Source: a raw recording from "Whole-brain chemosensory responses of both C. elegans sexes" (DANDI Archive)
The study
Adult C. elegans hermaphrodites and males (NeuroPAL strain with GCaMP6s in all neuronal nuclei) are held in a microfluidic chip while food, pheromone, odour, salt, osmotic and toxic cues flow past the nose in random order, 15 s each followed by 45 s of buffer, to compare chemosensory responses across the brain between the sexes.

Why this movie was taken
It is one recording of many, not chosen for what it shows, and may be uneventful. One adult hermaphrodite (20220327_h2) is folded in a U-shaped trap. 450 mM NaCl is delivered from 15.0 to 30.1 s, its first presentation in the recording, with buffer before and after. Left panel: head on the right (nose up), tail on the left, mid-body out of view; green is GCaMP6s (brighter means more calcium), magenta a calcium-insensitive red marker of neuronal nuclei; 0.4 µm per pixel. Small specks along the body can be gut autofluorescence. Right panel: the head enlarged 2x, GCaMP6s alone in gray. Each frame is a maximum projection of 23 spinning-disk planes, so depth is lost; 160 frames, about 0.38 s apart, are excerpted from 4981 volumes. Contrast is fixed; motion and bleaching are uncorrected.

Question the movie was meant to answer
Does GCaMP6s signal in any head or tail nuclei change around the salt delivery, and if so where, when and in which direction?

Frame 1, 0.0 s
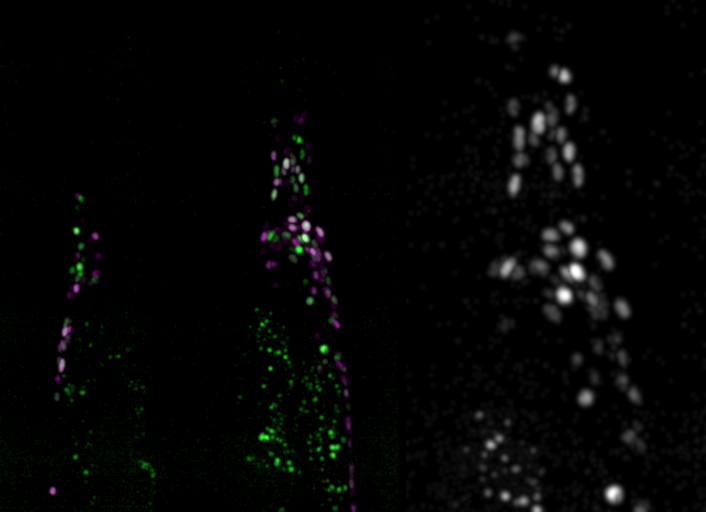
This hermaphrodite's nervous system, 302 neurons in all, is packed mainly into head and tail ganglia. In the head, an anterior cluster of nuclei flanks the pharynx. Behind a gap, where the nerve ring neuropil probably runs, lies a denser cluster of the lateral, dorsal and ventral ganglia, and motor neuron nuclei trail from it along the ventral cord. Tail nuclei would include the preanal and lumbar ganglia, and the granules behind the head are probably gut autofluorescence.

Sensory endings at the nose detect chemicals, their cell bodies behind the ring depolarise or hyperpolarise, and interneurons turn those signals into motor commands. Nuclear GCaMP6s follows this activity somewhat slowly. From other work, ASEL is excited by rises in NaCl and ASER by falls, while ASH detects noxious hyperosmolarity. Because 450 mM is both salty and hyperosmotic, it may engage all three.

The animal is now in buffer, 15 s before salt. GCaMP6s is uneven: several posterior-cluster nuclei are bright, others dim beside a clear red marker. This may reflect tonic or spontaneous calcium, or merely expression level and nuclear overlap in projection. One frame cannot separate these, nor identify cells, so it serves as the baseline.

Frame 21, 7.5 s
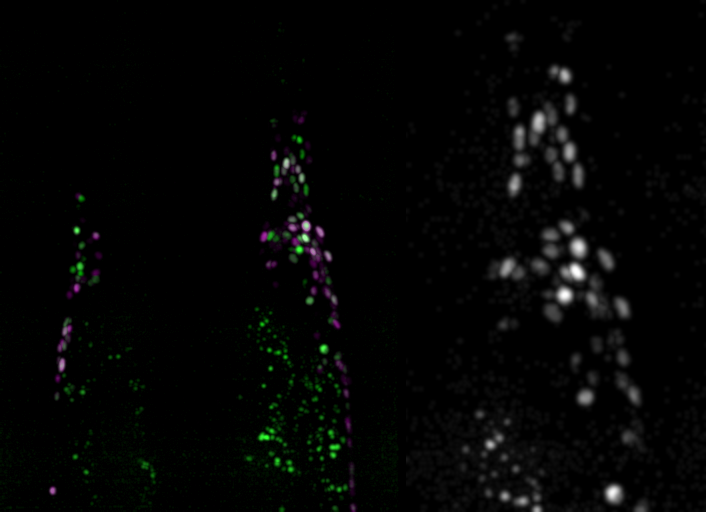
The nervous system stays at rest in buffer, but the worm is still settling in its trap. One nucleus at the dorsal front of the posterior head cluster loses about a third of its GCaMP6s over these 7.5 s, while its calcium-insensitive red marker halves. A ventral cord nucleus just behind the cluster gains about a fifth as its red marker doubles, and a tail nucleus dims by about a quarter in both signals. Because red changes at least as much as GCaMP6s each time, these nuclei are probably moving in depth relative to the imaged planes rather than changing calcium. The brightest posterior cells, the anterior pharyngeal group and most tail nuclei hold their levels.

This steadiness argues against the bright nuclei having been caught in brief calcium transients at the start. Sustained calcium or simply high GCaMP6s expression fits better, and the movie cannot yet separate these. In other whole-brain recordings of restrained worms, command interneurons and motor neurons can switch activity together without any stimulus. No such switch is visible here. The baseline for the salt response is therefore quiet in calcium, but single nuclei must be judged against their red marker.

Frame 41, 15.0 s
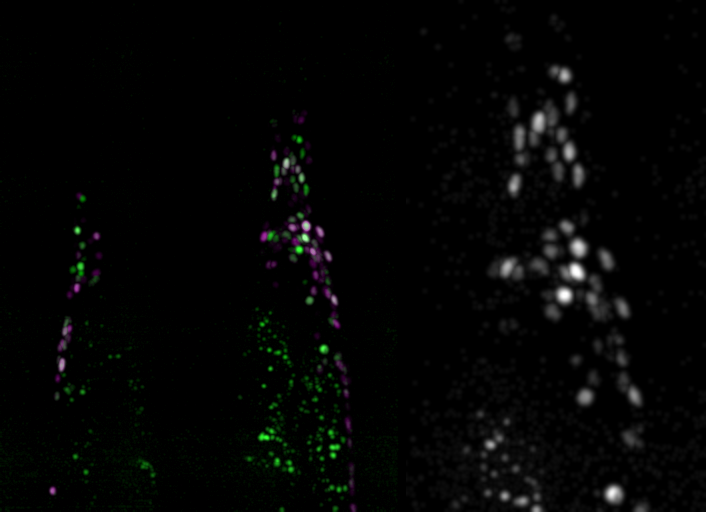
The nervous system is still at rest as buffer gives way to salt, while slow settling of the head continues. The ventral cord nucleus just behind the posterior cluster brightens by about 40% in GCaMP6s over these 7.5 s, but its red marker nearly doubles. The dorsal-front nucleus of the cluster dims further, as does a faint pair behind the cluster on the side opposite the ventral cord, again with their red markers. Movement in depth explains all three without any calcium change. The brightest posterior nuclei and the anterior pharyngeal group hold their levels, and so do most tail nuclei.

The bright cells have now stayed steady for 15 s, which further supports sustained calcium or high expression over brief transients. The current frame coincides with nominal salt onset. The fluid must still reach the nose, and calcium must build up in the nuclei, so the absence of a response here says nothing yet about salt sensitivity. A real response should appear as a GCaMP6s step that the red marker does not share, although spontaneous activity could still coincide with it.

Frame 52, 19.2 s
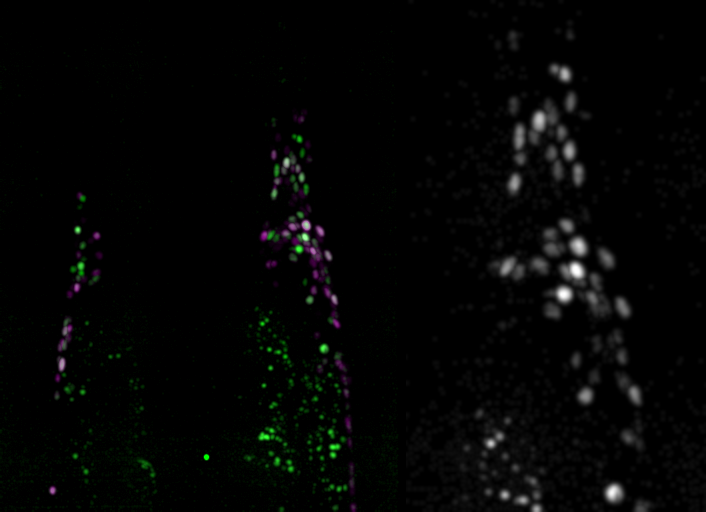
Four seconds into nominal salt delivery, no head or tail neuron shows a clear calcium response. The bright posterior-cluster nuclei, the anterior pharyngeal group and the tail nuclei keep their GCaMP6s levels, apart from dips of about a tenth in a few cells. The ventral cord nucleus that had been brightening levels off.

The body does respond mechanically. The head starts creeping toward the nose with the switch at 15.0 s and has moved about 0.2 µm, far too little for a withdrawal. Two of three other worms given the same salt in this dataset shift similarly this early, more than one given copper and one given odour. Hyperosmotic water loss is therefore a plausible cause, although flow of the denser fluid could also push the head.

In other recordings, ASEL responds quickly to a salt rise (PMC6333676), and ASH shows a robust ON response to noxious hyperosmolarity (PMC10050701), so a large response might have begun by now. Its absence does not show that these neurons are silent. Nuclear calcium lags, and a modest rise could be hidden by overlapping nuclei or, in the brightest cells, by display saturation. ASER would be expected to respond mainly when salt is removed. So far, salt has not triggered a visible brain-wide switch in activity.

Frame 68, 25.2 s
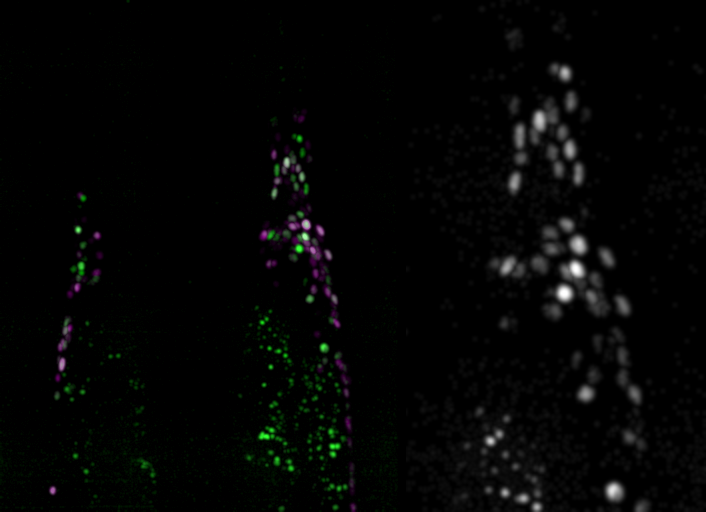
Ten seconds into nominal salt delivery, still no neuron shows a convincing calcium response, and the changes that do appear follow the movement of the head. A dim pair of nuclei behind the posterior cluster, on the side opposite the ventral cord, is near background in GCaMP6s at 19.2 s and roughly doubles by 25.2 s. Its red marker strengthens by about 40% over the same time, and the pair was already visible before salt, so nuclei drifting back into the imaged planes explain it better than a slow calcium rise. The ventral cord nucleus behind the cluster does the reverse, dimming by about a fifth while its red marker falls by a third.

The head keeps creeping toward the nose and is now about 0.4 µm from its position before salt. That slow creep fits continued water loss under high salt, or steady flow, better than a muscle-driven withdrawal.

The rest of the posterior cluster, most of the anterior pharyngeal group and the tail hold close to their levels. So salt has still not visibly triggered a strong ASEL- or ASH-like step or a brain-wide switch, although dim, overlapping or saturated nuclei could hide one.

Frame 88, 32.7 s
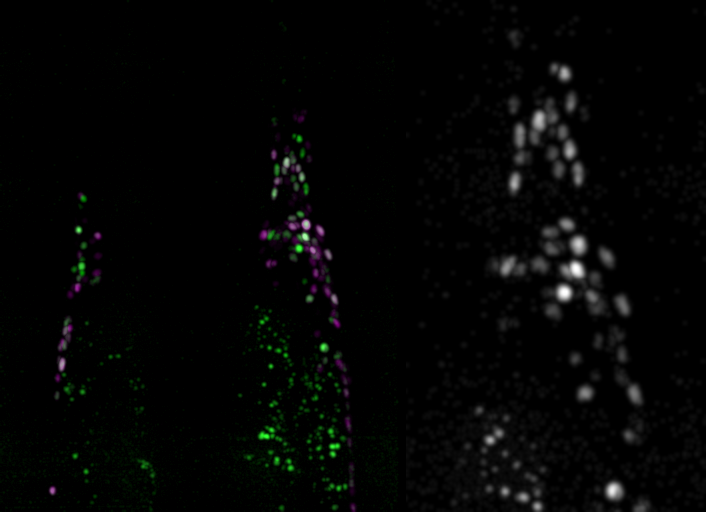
The head and tail neurons pass through the end of salt delivery with no clear calcium step. The dim pair behind the posterior head cluster, on the side opposite the ventral cord, brightens to about 30 s and is fainter again 2.6 s after nominal salt offset. Its red marker rises and falls with it, so this is movement in depth. The ventral cord nucleus behind the cluster reaches its dimmest near 30 s and then starts to brighten, also together with red. One dim nucleus just ahead of the isolated bright cell near the ventral cord is fainter from about 29 s while its red marker holds. That could be falling calcium, but the signal is so weak that noise or overlap fits as well.

The head's creep toward the nose reaches about 0.6 µm and begins to reverse within half a second of the switch back to buffer. This prompt reversal ties the movement to the salt solution, through water balance or flow, rather than to spontaneous behaviour.

Elsewhere, the brightest posterior nuclei, the anterior pharyngeal group and the tail stay near their earlier levels. In other work, falling NaCl excites ASER, which peaks within several seconds and decays slowly (PMC5224993). No such rise is visible yet, though nuclear calcium lags, so the next seconds are the better test of an OFF response.

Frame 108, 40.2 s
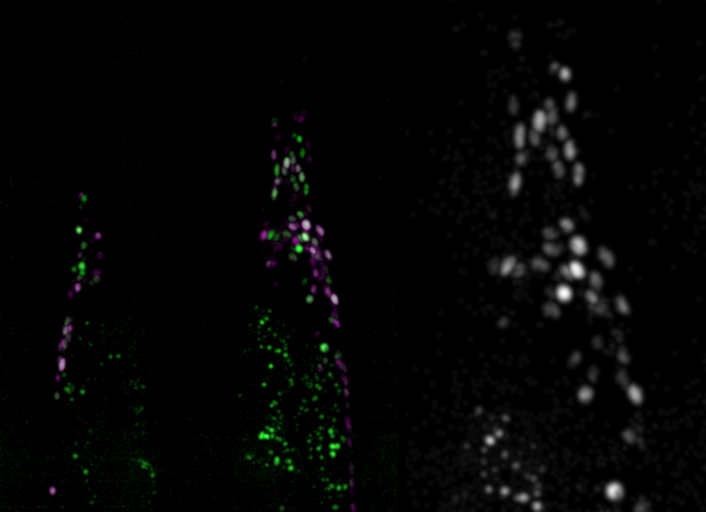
After the return to buffer, the largest change is in one ventral cord nucleus just behind the posterior head cluster. Its GCaMP6s nearly doubles between 32.7 and 40.2 s, with half the rise done by 34 s and a plateau from about 37 s. The timing would suit an ASER-like OFF response, but the red marker climbs just as steeply until it reaches the display ceiling, and the same nucleus brightened in both signals before salt. Movement in depth as the head relaxes after salt explains it.

The same reading fits a dimmer nucleus on the ventral side of the cluster, behind the brightest cells. It gains up to about 50% from about 34 s, and its red marker gains about 45%. More ventral nuclei fade by only about a tenth, roughly in step with red or slow bleaching, so opposing calcium signals are not supported. A nucleus beside the brightest cell begins to emerge near 39 s, again with red.

The pair opposite the ventral cord changes little. The brightest nuclei and tail hold nearly steady, and a few anterior pharyngeal nuclei dim slightly along with red. No neuron shows a calcium rise that its red marker does not share, so ASER's expected OFF response is either small, missed by the imaged planes, or hidden.

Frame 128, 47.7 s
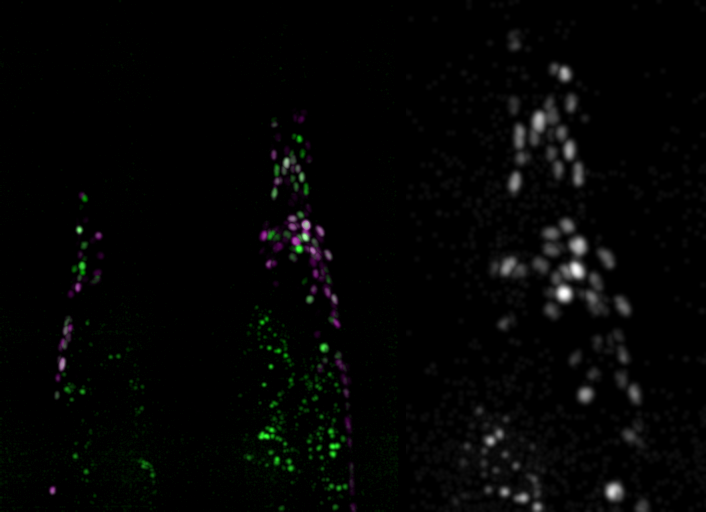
The head neurons show no convincing new calcium response about 17 s after nominal salt offset. Instead, the head is tilting or shifting in depth. Three nuclei brighten in GCaMP6s: one at the dorsal front of the posterior cluster, one beside its brightest cell, and the cells on the side opposite the ventral cord. The nucleus beside the brightest cell rises most, about fourfold with half of it done by 42.5 s. In all three the calcium-insensitive red marker also strengthens strongly, so movement explains these rises better than calcium does. The red marker of the largest riser reaches the display ceiling, so a smaller calcium contribution there cannot be excluded.

The ventral cord nucleus level with the isolated cell behind the cluster fades by half from about 42 s, and its red marker falls with it, so this is the same shift in reverse rather than falling motor neuron calcium.

The dim nucleus behind the brightest cells that rose after salt now loses much of its gain, and red does too. A passage through the imaged planes fits this better than an OFF response. The anterior pharyngeal group and tail GCaMP6s stay close to their earlier levels.

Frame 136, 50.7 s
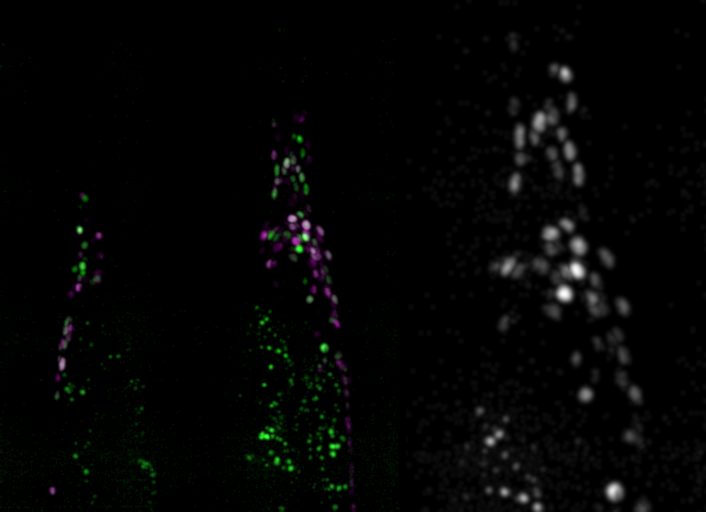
The head continues to shift in depth, and this is probably what brightens a single neuron at the dorsal front of the posterior cluster. Its GCaMP6s nearly doubles between 47.7 and 50.7 s, with the rise starting near 46 s. Its red marker grows at least as strongly until it reaches the display ceiling, so the rise is not evidence of calcium.

Other nuclei support a shared movement. The neuron just behind it dims by about a fifth in both signals, a bright neighbour toward the ventral side begins to fade, and nuclei along the ventral edge dim along with red. The anterior pharyngeal group no longer holds steady: several of its nuclei lose 10 to 20% of GCaMP6s while their red marker drops further. Some cells are entering the imaged planes as others leave them, as a slow tilt or roll would do.

The change comes nearly 19 s after nominal salt offset, too late for a direct ASER-like response in any case. The dim nucleus behind the brightest cells is back near its level before salt. The brightest cell of the cluster and most tail nuclei hold steady, with no brain-wide calcium switch.

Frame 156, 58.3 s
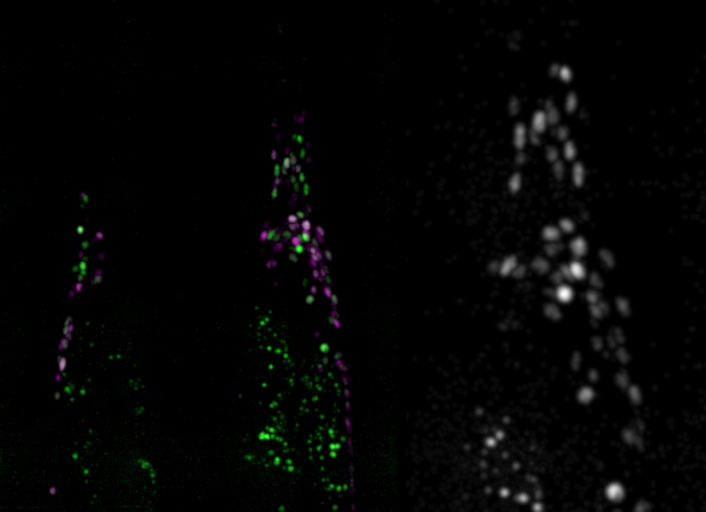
The head circuit shows no clear calcium event about 28 s after nominal salt offset, but the depth shift reaches its extreme. The dorsal-front neuron of the posterior cluster peaks in GCaMP6s near 54.5 s and is about a third dimmer by 58.3 s. Its red marker saturates the display at the peak and has begun to fall too, so its apparent transient follows movement.

A whole set of nuclei dims at the same time. One of the bright cells of the posterior cluster loses about 30% of its GCaMP6s by 56 s, and so do the neuron behind the dorsal-front cell and others on the ventral side. Several anterior pharyngeal nuclei fade as well. Where the red marker is below the display ceiling, it falls as much or more, which rules out a widespread inhibition as the simplest reading. The nuclei behind the cluster, opposite the ventral cord, fade almost to background together with red.

The dim nucleus behind the brightest cells, briefly a candidate OFF cell, now sits at or just below its level before salt. The cluster's brightest cell is unchanged. A tail nucleus also passes through a maximum near 54 s in both signals, so the shift may involve the whole animal in the trap.

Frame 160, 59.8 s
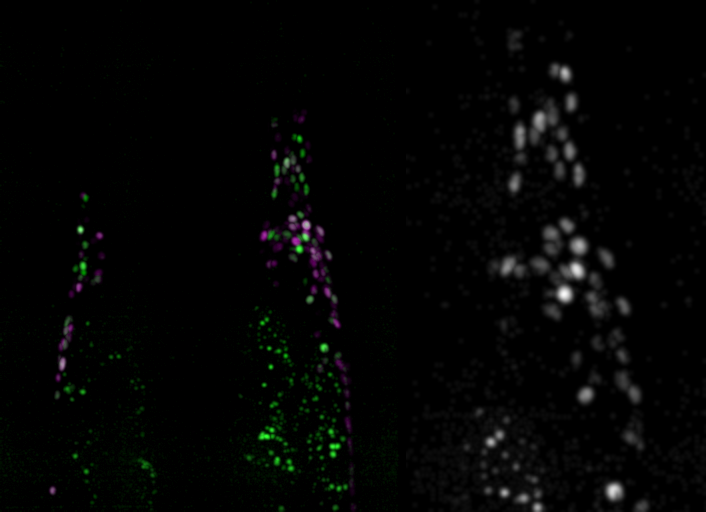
The neurons end the recording without a clear calcium step, nearly 30 s after nominal salt offset, while the head drifts back from its depth shift. Over these last 1.5 s the dorsal-front neuron dims by about a fifth in both GCaMP6s and red. The neuron behind it, its bright neighbour and nuclei along the ventral edge recover part of what they had lost, most of them visibly in red too. The anterior pharyngeal group and tail stay as they were.

Across the minute, this first 450 mM NaCl pulse produced no obvious ON or OFF response, brain-wide switch or withdrawal. The large changes, in the ventral cord nucleus after salt and the dorsal-front nucleus near 54 s, appear in the calcium-insensitive marker as well and are best read as movement. What clearly followed the salt was mechanical: the head crept about 0.6 µm toward the nose during the pulse and began to return as buffer came back. Weak ASEL, ASER or ASH responses could still be hidden by overlap, saturation, movement or low signal. Establishing a salt response would need nuclei tracked in depth, red-normalised traces, NeuroPAL identities and repeated presentations.

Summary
In *C. elegans*, sensory endings at the nose detect salt and osmolarity. Their cell bodies lie behind the nerve ring and pass signals to interneurons and motor neurons, whose calcium nuclear GCaMP6s reports with some delay. Here no neuron made a convincing calcium step, but the head moved. In buffer (0 to 15 s), the dorsal-front nucleus of the posterior cluster dimmed and a ventral cord nucleus brightened, both with their red marker. During salt (15.0 to 30.1 s), the head crept about 0.6 µm toward the nose, while a dim pair opposite the ventral cord faded and returned together with red. After salt, the creep partly reversed. The ventral cord nucleus nearly doubled (plateau about 37 to 41 s) and faded again. From about 46 s the dorsal-front nucleus brightened to a peak near 54.5 s, while several other posterior and anterior pharyngeal nuclei dimmed by 10 to 50% and some recovered partly at the end. Red changed with GCaMP6s wherever it was below the display ceiling, so a depth shift or roll explains these events. No brain-wide switch or withdrawal occurred.

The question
No convincing salt-linked calcium change appears in any head or tail nucleus that could be measured. Comparing GCaMP6s with red before and after each switch gave no rise of more than about 12% that was above noise and unmatched by red. An artificial sustained 50% rise added to the same traces was found in about three quarters of the 38 head nuclei usable for the test, so a large, lasting response in those would have been seen. In one male of this dataset given the same salt, a head nucleus dims by about a third during the pulse with steady red, so such changes can be detected. The answer stays partial. About half of the head nuclei picked out were too dim or saturated in red, strongly moving ones escape the test, and brief transients or cells hidden by overlap could be missed. ASEL, ASER and ASH cannot be identified.

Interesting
1. The head creeps toward the nose from the 15.0 s switch and starts back within half a second of 30.1 s. One of three other salted worms moves as far and partly returns; two move less. One copper worm and one odour worm show little or slower movement. Worms lose about 15% of body size in 400 mM sorbitol (PMC12633729), so osmotic water loss is plausible, but flow of denser fluid is not excluded. I am confident of the movement, not its cause. An impermeant osmolyte, a flow-matched buffer switch and osmotically resistant mutants would test this.

2. The nucleus beside the brightest cell rises several-fold from about 39 s, with half of the rise done by 42.5 s. Its red marker rises three- to fourfold where unclipped, so movement accounts for most of it, but a smaller calcium rise could add to it. Confidence is low. The unclipped raw volumes, tracked in depth, would settle it.

3. The tail tip bends steadily toward the head side by about 1.8 µm over the minute, while nuclei farther up the tail move 0.2 µm or less. It begins before salt, so muscle tone or passive relaxation in the trap is more likely than a salt effect. A paralysed control or body-wall muscle calcium imaging would tell.

